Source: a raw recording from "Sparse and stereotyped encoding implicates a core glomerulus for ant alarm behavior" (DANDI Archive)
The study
The authors use two-photon microscopy to image the antennal lobe, the brain's first smell centre, in living clonal raider ants (Ooceraea biroi) given alarm pheromones, general odorants or paraffin oil (negative control). They ask how alarm pheromones are represented across glomeruli and how alike this is between individuals.

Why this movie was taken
It is one of many odour trials, from the unilateral alarm pheromone experiment, and was not chosen for what it shows. A transgenic worker, 97-104 days into adulthood, expresses GCaMP6s in olfactory sensory neurons, whose axons end in glomeruli; brightness rises with calcium. The alarm pheromone 6-methyl-5-hepten-2-one (48%) was given from 2.3 to 7.3 s. Left: fluorescence, with dim planes brightened. Right: largest rise over the pre-stimulus baseline among planes, black 0% or less, white +150%; falls are not shown. Right antennal lobe; up lateral, right anterior, though the picture may be rotated or mirrored. Maximum projection of 8 planes, 15 µm apart, 35-140 µm deep, so depths are merged. 40 frames cover 0-141.5 s, about 3.6 s apart (one volume in 3), so very few fall within the stimulus. Pixels 0.385 µm. Sideways shifts were corrected; bleaching and depth drift were not. Tissue movement or drift can cause speckle, patches or bright edges at right.

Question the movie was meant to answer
Does calcium in the sensory axons change around and after this odour, and if so where, when and for how long?

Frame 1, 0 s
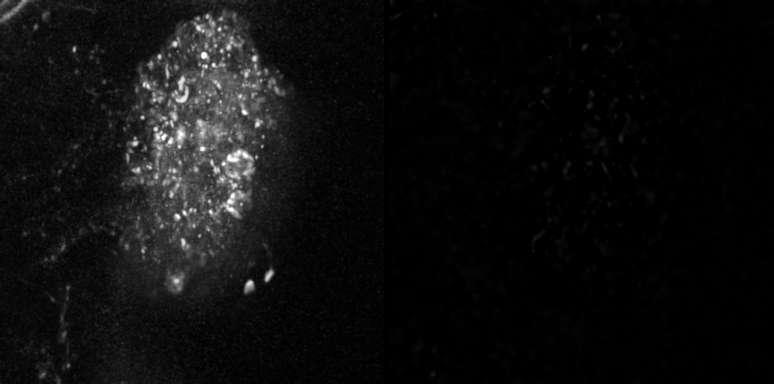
The axon terminals of the olfactory sensory neurons are seen here just before the odour. These neurons sit in the antenna, where odorant receptors, which in insects are themselves ligand-gated cation channels (PMC5145856), open when a matching molecule binds. Spikes then travel along the antennal nerve into the antennal lobe, and calcium enters the terminals to release transmitter. In insects generally, axons sharing a receptor converge on one glomerulus, where they meet projection neurons and local interneurons. Clonal raider ants have about 500 glomeruli (PMC11265976), so an odour's identity can be read from which ones light up.

GCaMP6s is only in the sensory neurons, so this movie reports the lobe's input, not its output. Resting fluorescence fills an elongated lobe packed with bright puncta, probably axon bundles and varicosities; a few rounded, rim-bright profiles on the anterior flank, the larger about 13 µm across, look like single glomeruli. Brightness here reflects indicator level and axon density as much as resting calcium.

The rise map is almost black because this moment is part of its own baseline, so it cannot show whether the axons are silent or steadily active. The experiment now asks which axons 6-methyl-5-hepten-2-one recruits, and for how long; GCaMP6s decays slowly enough that strong input may outlast the pulse in these sparse samples.

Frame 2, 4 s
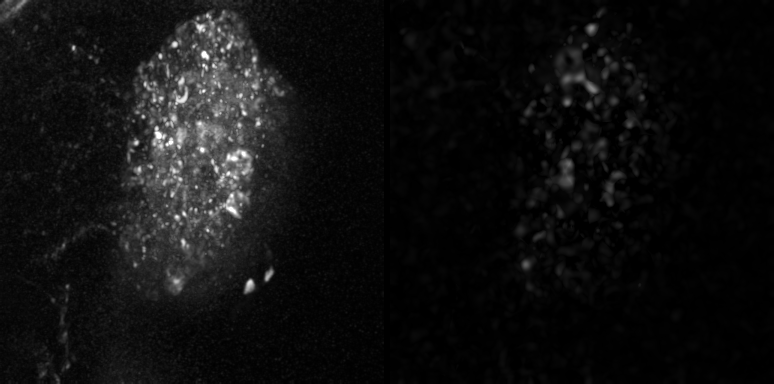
The lobe has probably shifted in depth about 1.3 s after the odour valve opened, and little of what rises now looks like sensory input. Its mean brightness is unchanged since 0 s, so puncta have been exchanged rather than many terminals filling with calcium. The rim-bright glomeruli on the flank also look different, perhaps because the ant moved.

The most extensive rises are a ring-shaped profile near the lateral end, brightest where a branch runs along one edge, and a compact patch in the middle of the lobe. Both are broad enough to be part of a glomerulus. However, in a separate trial of this ant with another alarm pheromone, the same branch and mid-lobe patch appeared within about 0.1 s of the valve time, too early for an odour response, so they are more likely structures brought into a sampled plane. A punctum at the lateral tip and a spot near the posterior-medial edge rise too.

The pulse has only begun: in this lab's analyses of such trials, the first five volumes count as baseline because responses are not usually detected before then (PMC11265976), so a true response may still be to come. It should fill a whole glomerulus and outlast these jumps.

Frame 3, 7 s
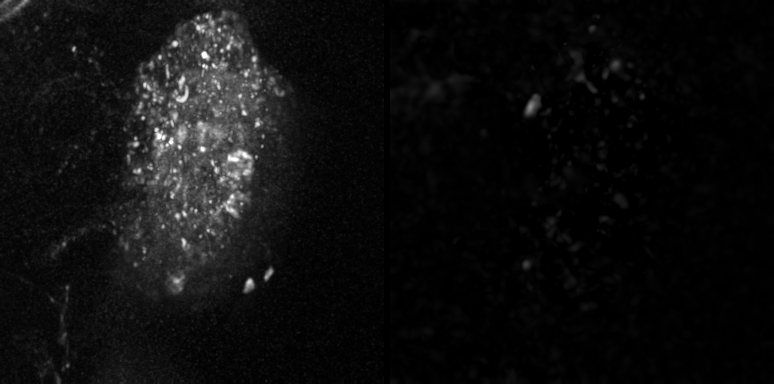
A small group of sensory axons may now be responding as the odour pulse ends, in a compact oval at the lobe's posterior edge, toward its lateral end. A weaker, elongated rise of about 36% lay there at 4 s, one among many, and it has grown to about 80%, the strongest in the lobe, while most of the other rises went dark. At roughly 3 by 6 µm it is much smaller than the flank glomeruli, so it could be a small glomerulus or part of one whose terminals share a receptor for 6-methyl-5-hepten-2-one. The build-up could reflect odour travelling to the antenna and calcium accumulating over several seconds. A bright structure moving into a sampled plane could look the same, and faint streaks newly visible in tissue posterior to the lobe show that such movement continues, so this remains a candidate.

The mid-lobe patch from 4 s has almost gone while odour was still on, which fits movement; the ring near the lateral end survives only as a dim remnant. Widespread sensory input is not visible, and the flank glomeruli show almost no rise yet. If the oval is a calcium response, it should stay in place and fade over the next seconds.

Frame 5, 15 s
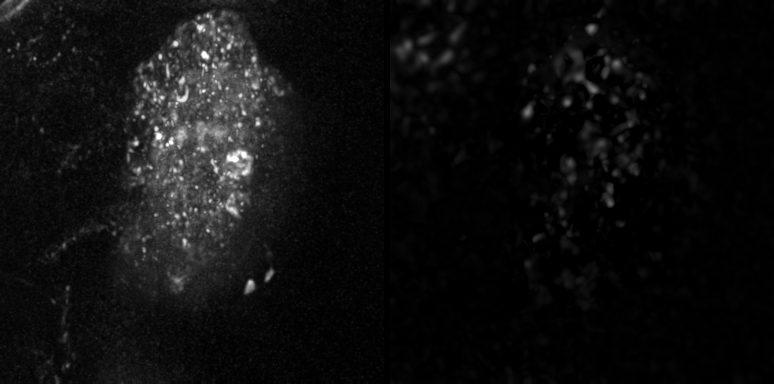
The sensory axons of the larger flank glomerulus may now be taking up calcium, a few seconds after the valve closed. It showed almost no rise at 7 s, but by 11 s its core is about 9% brighter and holds at 15 s, and a faint rise of 10-15% spreads through its interior while its smaller neighbour and the lobe as a whole dim slightly. Filling of a whole glomerulus suits axons that share a receptor. In a separate trial of this ant with this odour the same glomerulus filled much more strongly from about 8-10 s, and it did not with 3% 4-methyl-3-heptanol, so this late onset is plausible. So small a rise could still be partly a depth change.

The oval at the posterior edge dims at 11 s; at 15 s its core recovers to about 70% while it shrinks toward its medial end. A shift in shape along with a rebound suits a structure sliding through a sampled plane better than simple calcium clearance.

Other rises spread through much of the lobe, faintly at 11 s and more strongly by 15 s. This is probably mostly movement: patches also appear in tissue outside the lobe, and the branched rise near the lateral end runs between dark rounded profiles rather than filling them.

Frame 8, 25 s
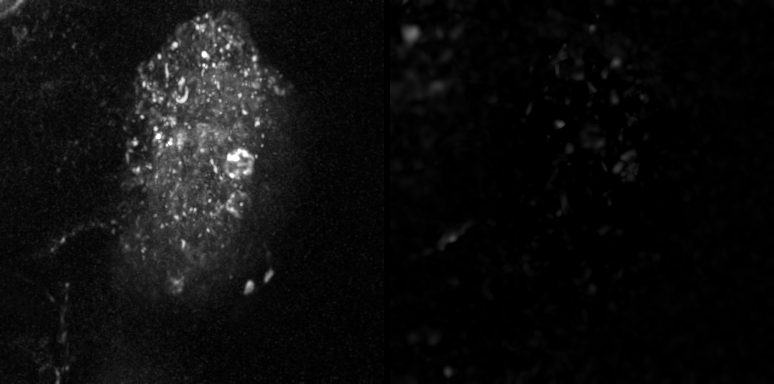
The larger flank glomerulus keeps its modest rise through 25 s, about 18 s after the odour ended, while most of the lobe's other flicker is probably the brain moving between depths. The glomerulus's core stays some 11-15% above its 0 s brightness although the lobe has lost about 7%, and by 25 s the rise is divided among several lobes inside it. Lingering odour or continued firing would be needed to sustain calcium this long; a slow depth change is the alternative, but its smaller neighbour does not brighten with it.

The scattered rises dim at 18 s, return at 22 s in nearly the same places as at 15 s, then mostly vanish by 25 s, and the branched rise follows them. The lobe resembles its resting view more at 18 s than at 15 or 22 s, which favours movement over repeated calcium entry. Puncta outside the lobe do not follow this cycle: they are still raised at 18 s and weaken at 22 s. By 25 s a compact body and a slender process have appeared out there instead, so different tissue is coming into focus.

The candidate at the posterior edge is now a faint sliver. It did not regain its 15 s level at 22 s when the spots in the lobe did, so part of its fade may be real calcium clearance, though movement could still explain it.

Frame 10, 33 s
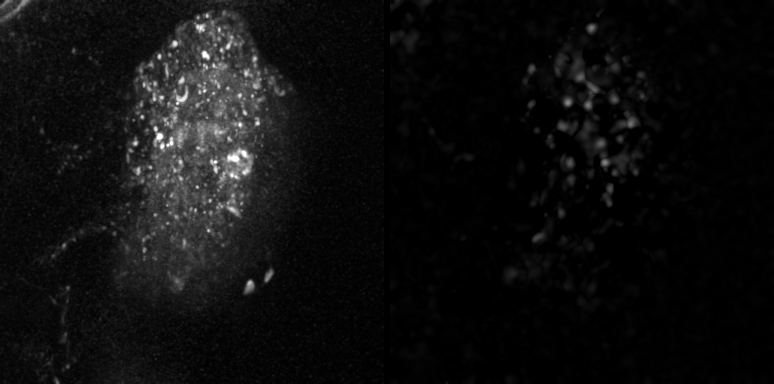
The brain has probably slid back to, or slightly past, the depth it held at 15 and 22 s, so the spots that return now are not good evidence for a new round of sensory firing 26 s after the odour ended. Rises come back faintly at 29 s and strengthen by 33 s as many small spots across the lateral and middle lobe, with the branched rise again threading between dark rounded profiles. The lobe's puncta resemble their resting arrangement less at 33 s than at any earlier moment, which supports movement.

Tissue outside the lobe quietens meanwhile: the compact body seen at 25 s is still there at 29 s and has faded by 33 s. Spontaneous calcium entry in some axons cannot be excluded, but no new glomerulus clearly fills.

The larger flank glomerulus still holds its rise, its core remaining about 11-14% above its 0 s brightness, so if this is calcium it has lasted more than 20 s after the pulse. Its smaller neighbour stays dim, keeping the slanted streak it has shown since 4 s.

The candidate at the posterior edge does not regain its oval; only small spots lie along that border. That remains compatible with a brief, already cleared response, but does not prove one.

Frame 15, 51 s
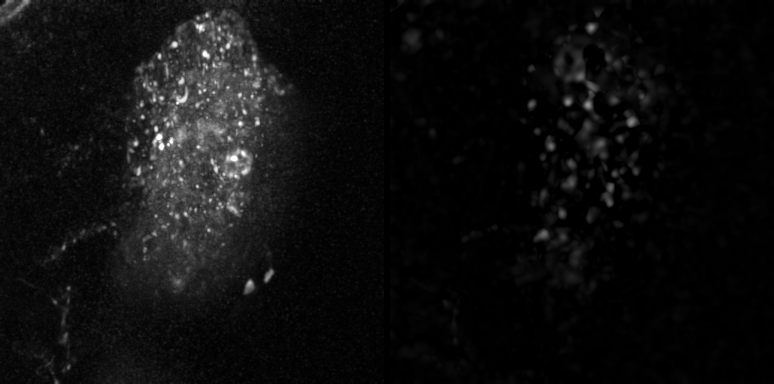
The larger flank glomerulus loses its modest rise in this interval, and no other glomerulus starts to respond 29-44 s after the odour ended. Its core, about 11% above its 0 s brightness at 33 s, is back at that level by 36 s and stays close to it through 51 s. A fall within one sampling step is abrupt for terminals that had stayed bright for over 20 s, so a depth change probably contributes, alongside slow bleaching.

The rest of the lobe has probably settled near a depth different from its baseline. Nearly the same small spots and branched rise persist throughout, dimming around 40-44 s and recovering by 47-51 s. Such a fixed pattern suits puncta held at a new level better than terminals firing and clearing calcium, though slow ongoing activity in some axons cannot be ruled out.

Near the lateral end, a dark-centred ring becomes clearer by 51 s beside a dark rounded profile. It probably marks a glomerulus's axon-rich rim cut at a new level, since its centre does not fill. Outside the lobe, a compact body rises at 44-47 s and fades, almost where one appeared at 25-29 s, perhaps entering and leaving focus again.

The posterior-edge candidate has not regained its oval.

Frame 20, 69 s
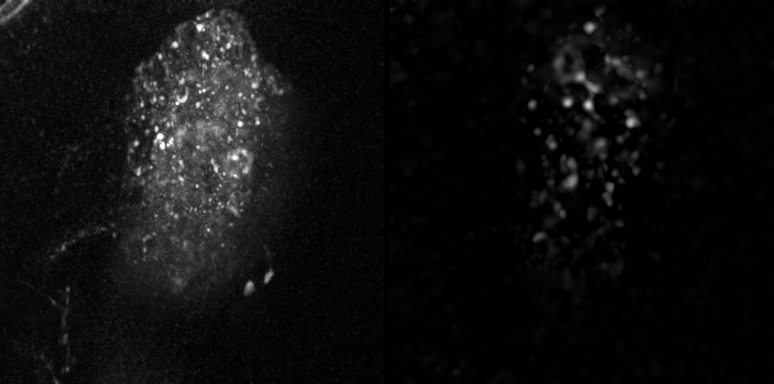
The sensory axons still show no new odour-locked activity 44-62 s after the pulse; the lobe seems to be holding near its displaced depth. The same spots, the dark-centred ring near the lateral end and the branched rise beside it all stay in place. They dim slightly around 62 s and are somewhat brighter by 69 s. GCaMP6s in terminals clearing calcium after a 5 s odour should fade steadily, so this fixed, flickering pattern better suits axon-rich structures held off their baseline level.

The ring's centre stays dark while its inner border and the adjoining branch brighten, again marking edges rather than a filled glomerulus. A diffuse rise toward the medial end mostly fades by 58 s, while a small mid-lobe cluster strengthens only at 69 s; local calcium entry there cannot be excluded. The larger flank glomerulus keeps dimming, faster than the lobe as a whole, so it is either losing calcium or drifting out of its sampled plane.

At the posterior-edge candidate the oval has not come back. A rounder spot, about 3 µm across, sits over its lateral end and flickers with the other spots, so it is probably a displaced punctum rather than a renewed response.

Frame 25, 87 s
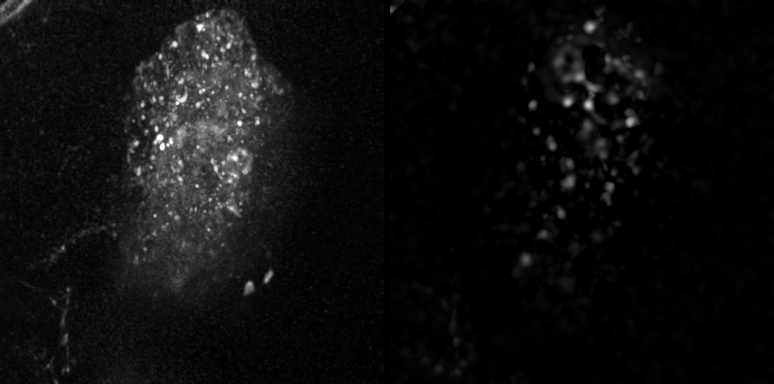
The sensory axons show no renewed response to the odour 66-80 s after it ended, and most of the lobe still seems held at its displaced depth. The lateral ring, the branched rise and the scattered spots keep their places with only slight flicker. The mid-lobe cluster I flagged at 69 s shrinks instead of spreading through a glomerulus, which weakens the case for a calcium event there.

One local change stands out: a compact spot at the posterior edge, toward the medial end, appears faintly at 80 s, is clearest at 83 s and dims slightly by 87 s. A spot rose in nearly the same place at 4-11 s and faded, so this is probably a structure returning to a sampled plane. Repeated calcium entry into a few terminals could also produce it. A branched process outside the lobe, on the same posterior-medial side, also rises weakly from 73 s, which favours a small local tilt or depth shift.

The early posterior-edge candidate, far from this spot, shows no oval; the small round spot over its lateral end persists with the rest of the fixed pattern. The larger flank glomerulus changes little.

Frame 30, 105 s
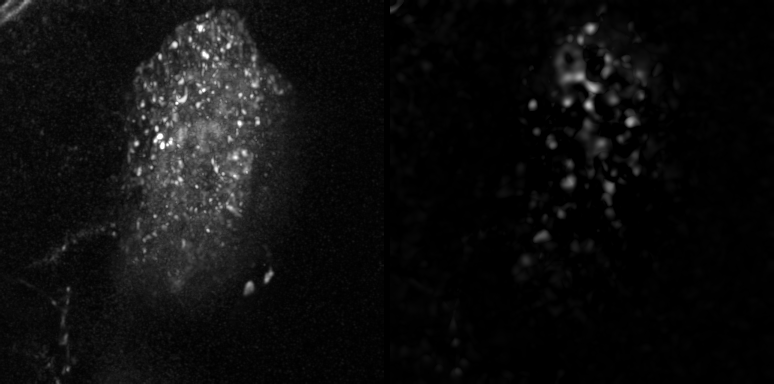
The sensory axons still show no odour-linked activity 80-98 s after the pulse ended, and the lobe remains near its displaced depth. The lateral ring, the branched rise and most spots stay in place. By 105 s the ring's border nearest the branch brightens while its centre stays dark, so no whole glomerulus is filling with calcium.

The small changes around this pattern suit slight tissue movement. A thin arc beside the dark rounded profile appears at 91 s and is largely gone by 94 s, tracing an edge rather than terminals. Outside the lobe, the branched process on the posterior-medial side rises at 91-98 s, then fades.

The posterior-medial spot I flagged at 80-87 s dims by 102-105 s as its more lateral neighbour enlarges. This probably reflects a local shift, although calcium entry into a few terminals remains possible. The flank glomerulus also shows less of its rim by 105 s. At the early posterior-edge candidate only the small round spot remains, steady with its neighbours, and no oval returns.

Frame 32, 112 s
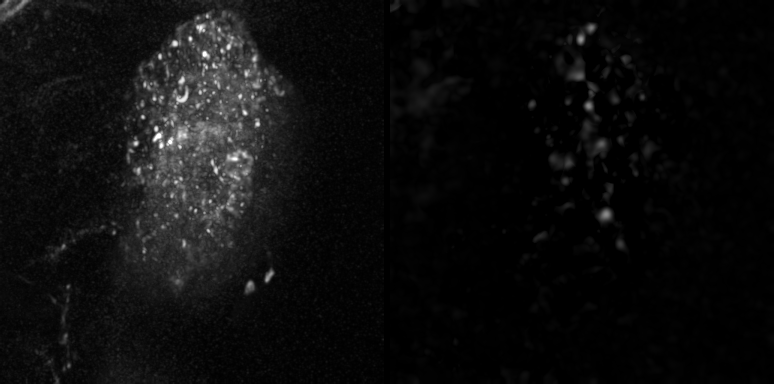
The brain has probably jumped to a different depth about 105 s after the odour ended, rather than many sensory axons falling silent together. The long-lasting pattern is unchanged at 109 s, then within one sampling step the lateral ring, the branched rise and most spots dim or shrink together. Calcium clearance could be that quick, but it would not explain why faint streaks and a diffuse rise appear in tissue posterior to the lobe at the same moment, much as they did at 7 s. The lobe's puncta also resemble their resting arrangement more than they have for about a minute, and the flank glomerulus regains a clearer rim, pointing to a partial return toward the resting depth. This sudden, shared loss strengthens the view that the fixed spots were displaced structures, not sustained input.

One compact spot in the medial half of the lobe is new at 112 s, with a weaker one further medially. Both are probably puncta entering focus, though spontaneous calcium entry into a few terminals is possible. At the early posterior-edge candidate the small round spot dims with the rest, as a displaced punctum should, and no oval returns.

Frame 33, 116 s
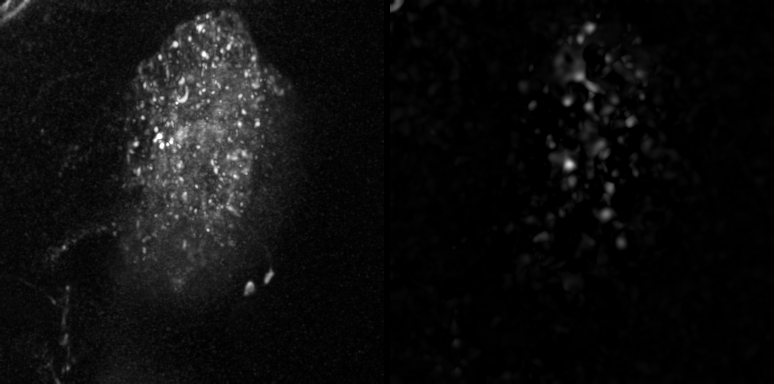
The brain has probably slid back to its displaced depth, undoing the jump at 112 s, so the sensory axons show no new odour response about 108 s after the pulse ended. The branched rise and the dark-centred ring near the lateral end return in their old places within one sampling step, along with many of the scattered spots. At the same time the streaks and diffuse rise in tissue posterior to the lobe vanish, and the flank glomerulus loses its rim again. Terminals firing independently would be unlikely to restore the same pattern while tissue outside the lobe reverses, which supports reading the 112 s loss as movement rather than calcium clearance.

The strongest rise is now a compact spot in the posterior half of mid-lobe, where a dimmer, double patch lay at 112 s. It is smaller than the ring and probably a punctum coming into focus, though calcium entry into a few terminals remains possible. The medial spot first seen at 112 s persists, slightly dimmer.

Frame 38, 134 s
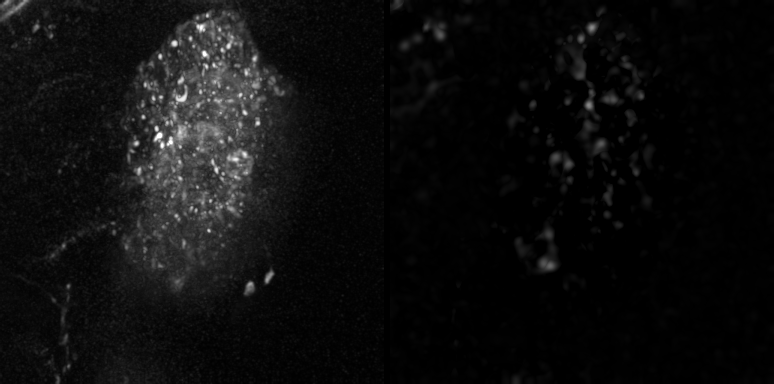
The sensory axons still show no odour-linked activity 109-127 s after the pulse ended, and the brain has probably shifted depth again by 134 s. The lateral ring and branched rise hold steady until 131 s, then dim together with most spots. At the same moment puncta and a thread brighten in tissue posterior to the lateral lobe, first faintly visible at 131 s, which calcium in lobe terminals would not explain.

Smaller events precede this. The bright mid-lobe spot at 116 s fades sharply by 120 s, while a compact spot appears beside a fainter one near the posterior-medial edge, then dims by 127 s. From 131 s a broader, irregular patch rises further medially and becomes the strongest rise in the medial lobe by 134 s, though a punctum at the lateral tip is stronger. The patch is large enough to include a glomerulus, so spontaneous input remains possible, but its onset alongside the shift outside the lobe favours movement. The early posterior-edge candidate does not return as an oval.

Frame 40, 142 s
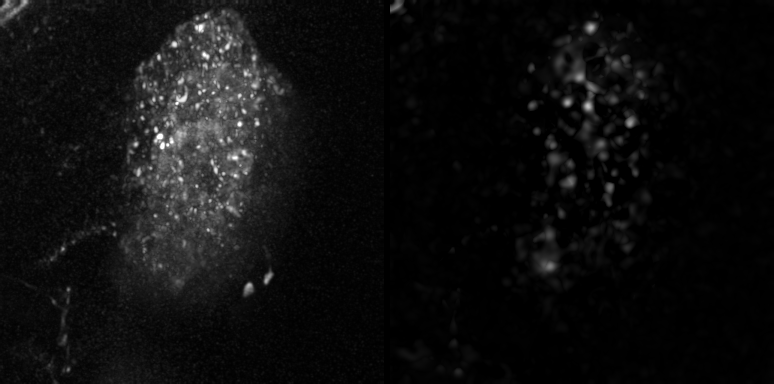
The sensory axons end the recording, about 134 s after the odour pulse, with no late response clearly tied to it. The brain has probably slid back toward its displaced depth: puncta posterior to the lateral lobe fade at 138 s and are gone by 142 s, while the branched rise and many familiar spots strengthen. Faint rises also appear in posterior-medial tissue outside the lobe by then, so the return may involve some tilt.

The broad medial patch stays in place throughout and is strongest at 138 s, though the posterior tissue has reversed. This weakens my 134 s argument that the two shared one movement. Spontaneous calcium entry into a glomerulus's terminals is now somewhat more plausible, but a local depth change remains possible.

Two candidate odour responses remain. The larger flank glomerulus filled weakly from 11 s and lost its rise after 33 s; the posterior-edge oval was brief, changed shape as the lobe moved and never returned. Neither is proven by this trial alone. It shows no widespread activation, but sparse sampling and drift could have hidden a small or short one.

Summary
Olfactory sensory neurons carry odour signals from the antenna to the antennal lobe, where, in insects generally, axons sharing a receptor converge on one glomerulus. GCaMP6s reports calcium entering these terminals, the lobe's input. At 4 s, during the odour, there were scattered rises but no net brightening, so the brain had mostly shifted. By 7 s a compact oval at the posterior edge, about 3 by 6 µm, had become the strongest rise; it shrank by 15 s and was a sliver by 25 s. From 11 s the larger flank glomerulus brightened by about 10% and faintly filled, stayed raised to 33 s and lost the rise by 36 s.

From 15 s, spots, a branched rise and later a dark-centred ring came and went in nearly fixed places to 142 s. Their abrupt loss at 112 s and 134 s, with opposite changes in tissue outside the lobe, suggests the brain shifted depth. A broader medial patch arose from 131 s and persisted to the end.

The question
The movie answers only partly. Sensory calcium did not visibly rise across much of the lobe in a sustained, odour-locked way. The better candidate is the larger flank glomerulus, weakly raised from 11 s to 33 s: in a separate trial of this ant with this odour it filled from about 8-10 s, by some 50-60%, and it did not with 3% 4-methyl-3-heptanol. Here the rise is small and ends abruptly, so a depth change may contribute. The posterior-edge oval, weak at 4 s and strongest at 7 s, is doubtful: it slid and rebounded as the lobe moved, and did not appear in the repeat trial. Later rises, as at 69 s, are probably mostly displacement; 112 s is the best evidence. The medial patch at 142 s is too late to tie to the odour. Sparse sampling and uncorrected depth drift could hide small or short responses.

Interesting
1. A broad medial patch rises from 131 s and stays at 142 s while posterior tissue reverses. Sensory terminals of one glomerulus might be spontaneously active. Confidence is low, since local tilt could explain it. Fast volumetric imaging with a calcium-insensitive red marker, without odour, would test this.

2. Two compact bright bodies lie just outside the lobe's anterior-medial edge throughout, one with a thin process. They could be labelled cell bodies or axon swellings. Their presence is certain, their identity not. Nuclear staining and tracing the process would separate these; cell bodies would suggest expression beyond antennal sensory neurons.

3. The two rim-bright anterior-flank glomeruli behave differently. The smaller dims from 7 s; the larger first brightens to about 25 s, then dims more than the lobe does through 142 s. The larger might be tuned to this odour, with calcium later falling below its start, perhaps through presynaptic inhibition. The difference is clear; its cause is not, since depth drift or bleaching could produce the later loss. Depth-corrected repeats alternating this odour with paraffin oil, then GABA-receptor blockers, would test it.

